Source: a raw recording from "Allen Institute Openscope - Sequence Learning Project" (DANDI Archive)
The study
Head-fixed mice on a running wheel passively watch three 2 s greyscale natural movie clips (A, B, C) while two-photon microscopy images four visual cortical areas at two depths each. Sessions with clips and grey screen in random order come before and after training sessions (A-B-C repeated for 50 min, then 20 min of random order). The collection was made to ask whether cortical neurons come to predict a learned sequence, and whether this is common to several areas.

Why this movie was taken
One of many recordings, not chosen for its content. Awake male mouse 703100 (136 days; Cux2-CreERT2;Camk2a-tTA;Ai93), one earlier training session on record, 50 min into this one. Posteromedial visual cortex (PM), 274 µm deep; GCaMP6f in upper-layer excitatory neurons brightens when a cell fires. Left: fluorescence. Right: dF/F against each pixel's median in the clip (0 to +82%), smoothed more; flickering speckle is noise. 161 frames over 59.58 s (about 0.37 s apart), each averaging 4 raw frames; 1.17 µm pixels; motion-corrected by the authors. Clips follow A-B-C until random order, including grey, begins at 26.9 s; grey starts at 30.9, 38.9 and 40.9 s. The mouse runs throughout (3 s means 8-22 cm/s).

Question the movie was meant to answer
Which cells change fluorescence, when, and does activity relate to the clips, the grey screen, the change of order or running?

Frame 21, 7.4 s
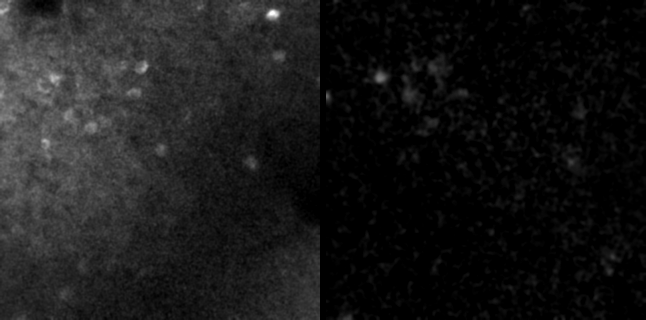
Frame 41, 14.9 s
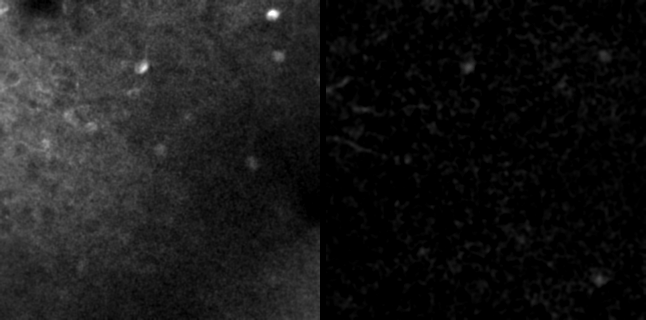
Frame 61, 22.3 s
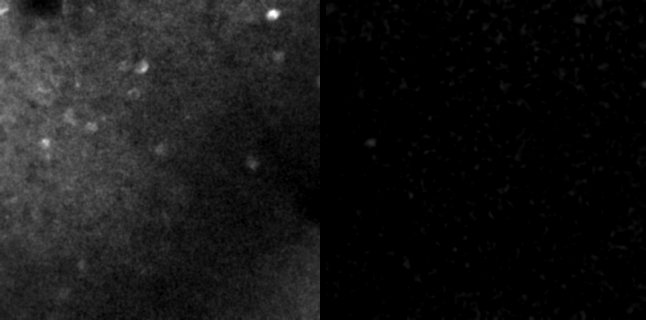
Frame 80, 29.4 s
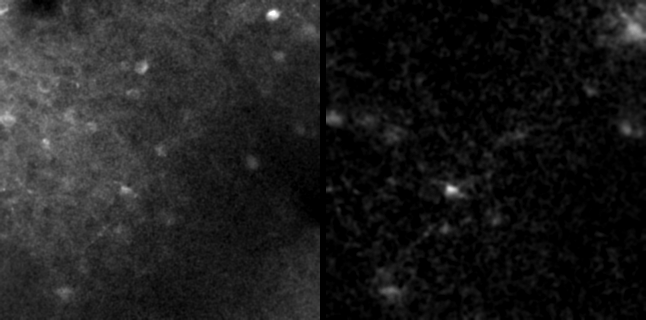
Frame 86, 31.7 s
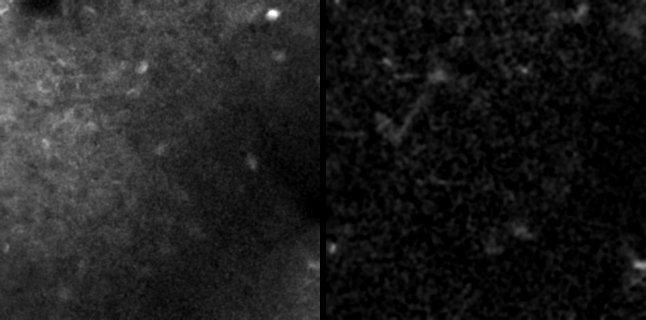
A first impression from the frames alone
A neuron locked to one moment of clip B while the order holds, then silent in B once the order is random. Frames and notes: it fires about 1.5 s into each ordered B (6.3, 12.3, 18.2 and 24.4 s, two of them weak) but in none of the three complete random-order Bs. Tuning to the image alone would predict responses in both blocks. Inference: the drive could depend on position in the learned sequence, or the cell could adapt, change with state, or move slightly out of focus. It is the most regular stimulus-locked cell of the minute.

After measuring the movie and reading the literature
A visual neuron tuned to a clip, not order
A mouse visual neuron answered a movie clip five times out of five in a repeated sequence and zero out of three once the order became random, but what is very probably the same cell answered four of six randomly ordered clips the day before, so at least then it did not need the learned order.

What cannot be settled comes first: on this day only three random-order Bs were filmed, so order dependence on this day is untested beyond them.

A small PM neuron fires at nearly the same moment of clip B in five of five ordered presentations, 1.3-1.6 s into B, with dF/F of 0.12, 0.45, 0.14, 0.54 and 0.145, and in none of three random ones. A soma-shaped filter finds the same, and a response as small as the weakest ordered one would be seen in 88-98% of frames. One further event falls in clip A. The observation stands, though 5/5 against 0/3 (p = 0.018) does not survive choosing one of 64 spots.

The suggested meaning is not supported. One day earlier, in random order, the spot registered to this soma answered four of six Bs at the same latency, after grey or C; it alone of 43 active spots there was so locked to B. Three days earlier, before recorded training, the spot is dim: its four highest frames all fall in that part of B, but only two of five Bs pass threshold, between one and four depending on the cut, and two of 129 other spots lock more strongly. Over the three movies 11 of 19 Bs and 0 of 71 other presentations pass. So the cell is very probably tuned to the clip, and on day 135 did not need the order.

Evidence against my reading is real. The two random-order Bs that followed A, one here and one on day 133, were both missed. The one here completes a C-A-B run; a single miss is expected one time in three, so it barely weakens context. At the earlier rates three misses have a probability of 0.037 to 0.094, and the days do not differ significantly (p = 0.12). A drop in gain or a state change may add: around the switch many spots start and others stop, and the event rate doubles, with similar running. The soma's disk is slightly dimmer later; surrounding focus is stable, but the resting soma is invisible. The cause of the misses is inferred.

Averaging and dF/F display cannot create the locked soma; the one-minute excerpt can make a variable cell look order-bound.

Fixed-time, variable-gain clip responses are known in V1 (PMC8397750), and movie responses drift (PMC8397766); order substitution had little effect in V1 layer 2/3 (PMC10849505). The record reports no results. What is left is one PM example, in one mouse. Binding to the sequence after a second training day stays possible at about 8%.

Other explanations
1. Order dependence acquired on the second training day (about 9%). For: 5/5 against 0/3 here. Against: tuning in random order on day 135 (4 of 6); C-A-B run missed (1 of 1, weak). Untested within day 136.

2. State, arousal or network change at the switch (about 40% as contributor, part of the best explanation). For: event onsets rise from 1.41 to 2.94 per s; of 64 active spots 12 fire only before, 41 only after, 11 both; (53,53) and (100,283) pass z 4.5 in all three random Bs and no ordered one, though not tested for B specificity. Spot (39,13) declined across ordered A (34, 10, 4.6, 4.4), so some change predates the switch. Against speed as cause: 14-20 cm/s at ordered, 15-21 at random B (3 s bins). Pupil and gaze unavailable.

3. Focus or motion (about 8%). Texture stable, but soma invisible at rest and its disk slightly dimmer.

4. Different cell in another movie: about 5% for day 135, 15-20% for day 133. Whole-field registration r 0.89 and 0.79; local patch at the cell 0.93 and 0.75 with residual 1 px.

5. Chance phase lock (under 1% for the ordered block).

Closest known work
Nearest, PMC8397750 (Xia 2021, opened): mouse V1 L2/3 cells answer repeated natural movie clips in sparse episodes, fixed in time, unstable in gain. Same: fixed moment, variable gain, same field over days. Differs: V1, GCaMP6s, weeks, no order change. Left as new: only one example in PM across an order change.

PMC8397766 (Marks & Goard 2021, opened): V1 movie responses drift over sessions; arousal did not explain it. It leaves higher visual areas open.

PMC10849505 (Knudstrup, opened): passive ABCD training in V1 L2/3; little evidence of errors to substituted order, a signal to omissions. Differs: gratings, V1, population averages.

PMC9981605 and PMC10860604 (abstracts only): responses to violations, not loss of one cell's response in random order. PMC7043888 (abstract only): familiar against novel images.

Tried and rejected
Weak random-block responses: none found by matched filter, which finds all five ordered ones; power 88-98% for the weakest ordered size, lower below it. Focus loss and drift: none measurable around the cell. Running speed: similar. Chance phase lock: rejected. A before B as a requirement: rejected for day 135 only. Other mouse at same pixel: 0 of 7 Bs. Threshold choice: z 2 to 4.5 leaves main 5/8 and day 135 4/6, but moves day 133 from 4/5 to 1/5 and gives up to 2 of 71 false passes at z 2.

Processing: each frame averages 4 raw frames, which limits latency to about 0.37 s and dilutes small events, but cannot produce a B-locked soma in the left panel. No repeated frames in the main movie, no saturation at the cell (maximum 133 of 255). The pixel median only sets the zero; I used a local annulus on the left panel. The one-minute excerpt is the real limit: it leaves three random Bs and could alone make a variable cell look order-bound.

rec_16015038 and rec_16014792 not opened (other mice).

